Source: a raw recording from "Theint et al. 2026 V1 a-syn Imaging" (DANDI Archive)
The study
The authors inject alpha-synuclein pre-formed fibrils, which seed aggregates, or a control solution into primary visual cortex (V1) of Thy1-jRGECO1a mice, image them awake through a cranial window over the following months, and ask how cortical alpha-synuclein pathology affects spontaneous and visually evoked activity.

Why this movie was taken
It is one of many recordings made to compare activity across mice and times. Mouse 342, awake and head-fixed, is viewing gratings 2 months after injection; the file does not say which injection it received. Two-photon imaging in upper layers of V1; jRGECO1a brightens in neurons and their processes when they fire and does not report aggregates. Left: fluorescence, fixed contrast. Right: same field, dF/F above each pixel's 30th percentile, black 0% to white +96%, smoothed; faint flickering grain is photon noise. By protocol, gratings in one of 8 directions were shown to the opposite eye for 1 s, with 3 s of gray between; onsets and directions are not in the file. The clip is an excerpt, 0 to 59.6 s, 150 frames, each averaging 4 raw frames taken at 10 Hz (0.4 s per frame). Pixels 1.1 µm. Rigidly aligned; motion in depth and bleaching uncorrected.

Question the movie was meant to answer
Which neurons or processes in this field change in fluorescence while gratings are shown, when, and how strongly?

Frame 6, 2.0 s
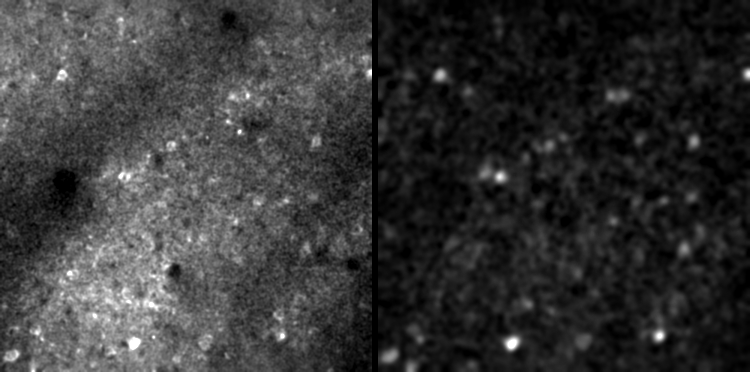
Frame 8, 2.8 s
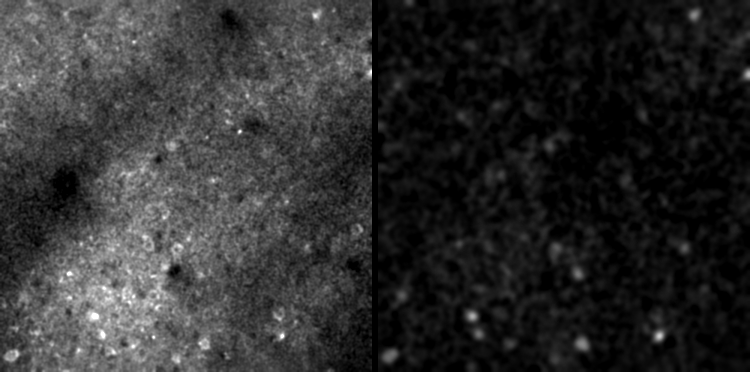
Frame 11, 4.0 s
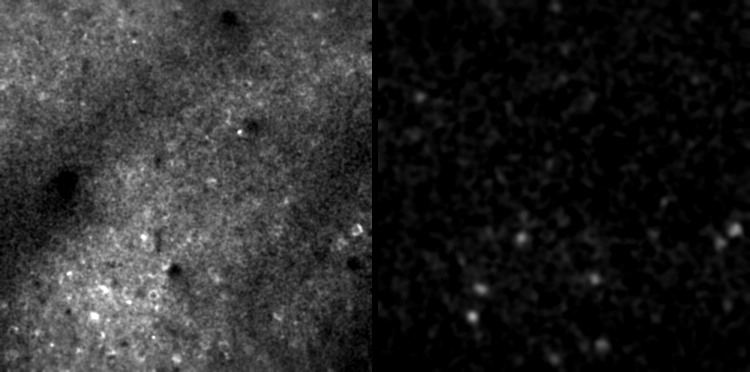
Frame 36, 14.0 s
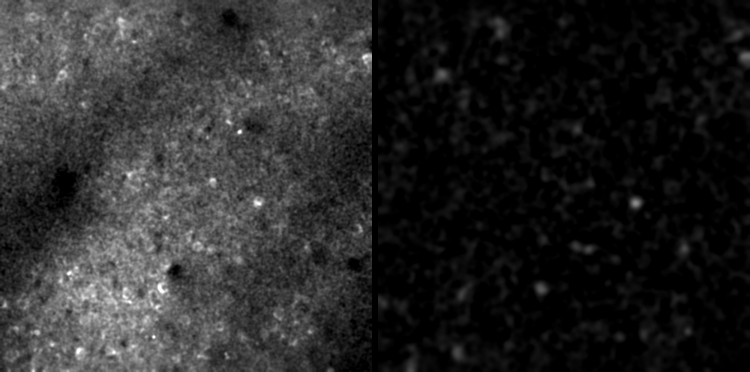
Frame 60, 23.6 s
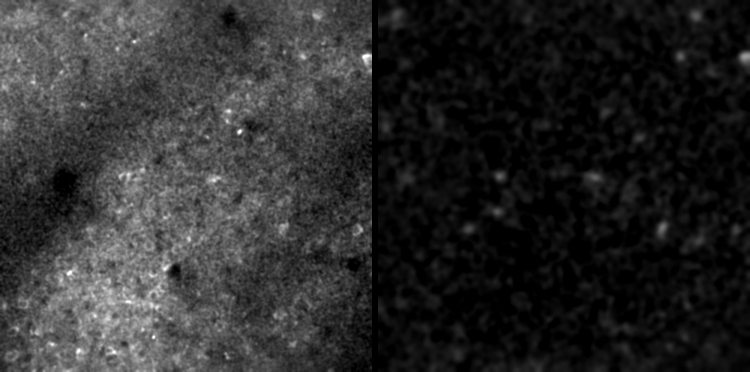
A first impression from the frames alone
Ensemble membership repeats every eight trials (32 s), and more weakly after four. The frames show volleys every 4 s with changing membership, and several volleys 32 s apart share cells and firing order (9.6 and 41.6 s; 13.2 and 45.2 s; 25.2 and 57.2 s). The earlier summary gives a mean pattern correlation of 0.34 at eight trials, against about -0.2 to 0.1 at other spacings. The protocol uses 8 directions, so a fixed stimulus order is the simplest inference. The movie itself would then carry the missing stimulus sequence, which could allow tuning to be recovered across the dataset's recordings.

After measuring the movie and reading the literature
Grating responses repeat in a fixed eight-trial cycle
In mouse visual cortex, the set of neurons that lights up at each grating returned eight gratings (32 s) later in all 28 comparable trial pairs of four recordings and in neither of two dark-screen recordings, so the gratings were very probably shown in a fixed repeating order.

What could not be tested comes first: there is no stimulus log, the full recordings are not available, and the preprint could not be opened. The order of the gratings is therefore inferred from the neurons.

Neurons in primary visual cortex prefer particular grating directions, so a repeated direction should recall the same cells. In this movie volleys come every 4 s, the protocol's trial length. Trials eight apart share their active cells (mean pattern correlation 0.25-0.35, 7 of 7 pairs positive), while shuffled order gives about -0.07. The match is sharp at 32.0 s, is missing from gray-period windows, appears in all four quadrants and survives removal of the 80 strongest spots. Removing lateral shift and image sharpness lowers it only from 0.35 to 0.31.

Three more grating movies, from two other mice, repeat it: 4 of 4 movies and 28 of 28 pairs. Patterns from the first cycle label 25 of 28 second-cycle trials; mouse 408 is weakest (p=0.033 with the phase search included). Neither of two dark-screen movies shows it, although a planted repeat is detected there. Those are later recordings and probably of other fields.

A fixed order of eight directions explains this best. The four-trial resemblance holds in three of four movies, and there volleys two or six apart are least alike, as orthogonal gratings should be. This fits a regular rotation (p=0.003, 0.03, 0.003), but the test was chosen afterwards, one of the three is not significant on lag 4 alone, and mouse 408 contradicts it. The rotation is claimed for two of three mice only.

Two details of the first report do not generalise. Repeated firing order exceeds unrelated trials in one of four movies, and a repeat in neuropil is clear only in mouse 342. Individual cells are also variable: 22 of 42 change their preferred trial between cycles.

Processing is an unlikely source. Spots came from the fluorescence panel, not the dF/F panel; averaging four frames and spatial smoothing cannot create a 32-s pattern repeat, and the dark-screen movies went through the same steps. Excerpting does limit the evidence to less than two cycles per movie.

The biology is ordinary. Repeatable V1 patterns and their circular geometry are in print (nearest PMC10959658). What remains new is a practical point: these unlabelled recordings disclose a repeating order, which also matters because randomising is the advised design. The log or the unread Methods would settle it.

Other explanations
1. Random or block-random order (under 3%): rejected by trial-order shuffles in each of 4 movies.
2. Arbitrary fixed order rather than a rotation (about 30% for the 342 and 306 movies; open and favoured for 408): gives lag 8 without the lag-4 rise and lag-2/6 dip together.
3. Internal 32-s rhythm, arousal or running (about 1%): common gain cancels in the correlation, gray windows are flat, dark-screen movies show nothing although a planted repeat is detected. The dark movies are 3 months later and could not be matched to the grating field.
4. Motion, focus, duplicate frames (about 1%): lag 8 persists after regressing shifts and sharpness (0.31, 0.40, 0.36, 0.17); no duplicates. True depth motion was not measured.
5. Learned sequence expectation: not tested; it would itself need a fixed order.
6. A few strong cells: rejected in the main movie.

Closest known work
Nearest: PMC10959658 (opened, passages): mouse V1 two-photon responses to rotated gratings form a circle, with opposite directions identified in orientation cells. Same: similarity geometry follows stimulus angle. Differs: known angles, dense sampling. Left as new: only that unlabelled recordings of this dataset reveal a repeating presentation order.
- PMC4338011 (opened, passages) and PMC4040453 (opened, passages): repeatable V1 population patterns to 8 directions decoded with known labels.
- PMC6181368 (opened, passages): Thy1-jRGECO1a V1 cells tuned among 8 directions.
- PMC4299654 (opened, passages): good design randomises stimulus order and stores it as metadata.
- PMC8376248 (opened, passages): evoked V1 ensembles over weeks, one direction per mouse.
- PMC11015011 (search opening only): unsupervised ensembles in V1.
- PMC10849505 (search opening only): sequence learning in V1.

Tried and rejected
- Random order, duplicate frames, lateral motion and sharpness, few-cell dominance, off-phase windows: rejected as causes.
- Matching cells between 306-866 and 306-867, or 342 grating and dark fields: no registration (peak z 4-6, against 39.7 for the overlapping dark pair), so a shared order could not be tested cell by cell.
- One shared order with one start direction across movies: not determinable; 342 and 306 similarity matrices correlate at several shifts, 408 at none consistently.
- 45- or 135-degree step: harmonic 3 exceeds harmonic 1 in all four, but beats random fixed orders only in 408 (p=0.0016); open.
- Repeated firing order: above other-lag trials in 1 of 4 movies; not kept.
- Repeat in neuropil: clear in 1 of 4 movies; not kept as general.

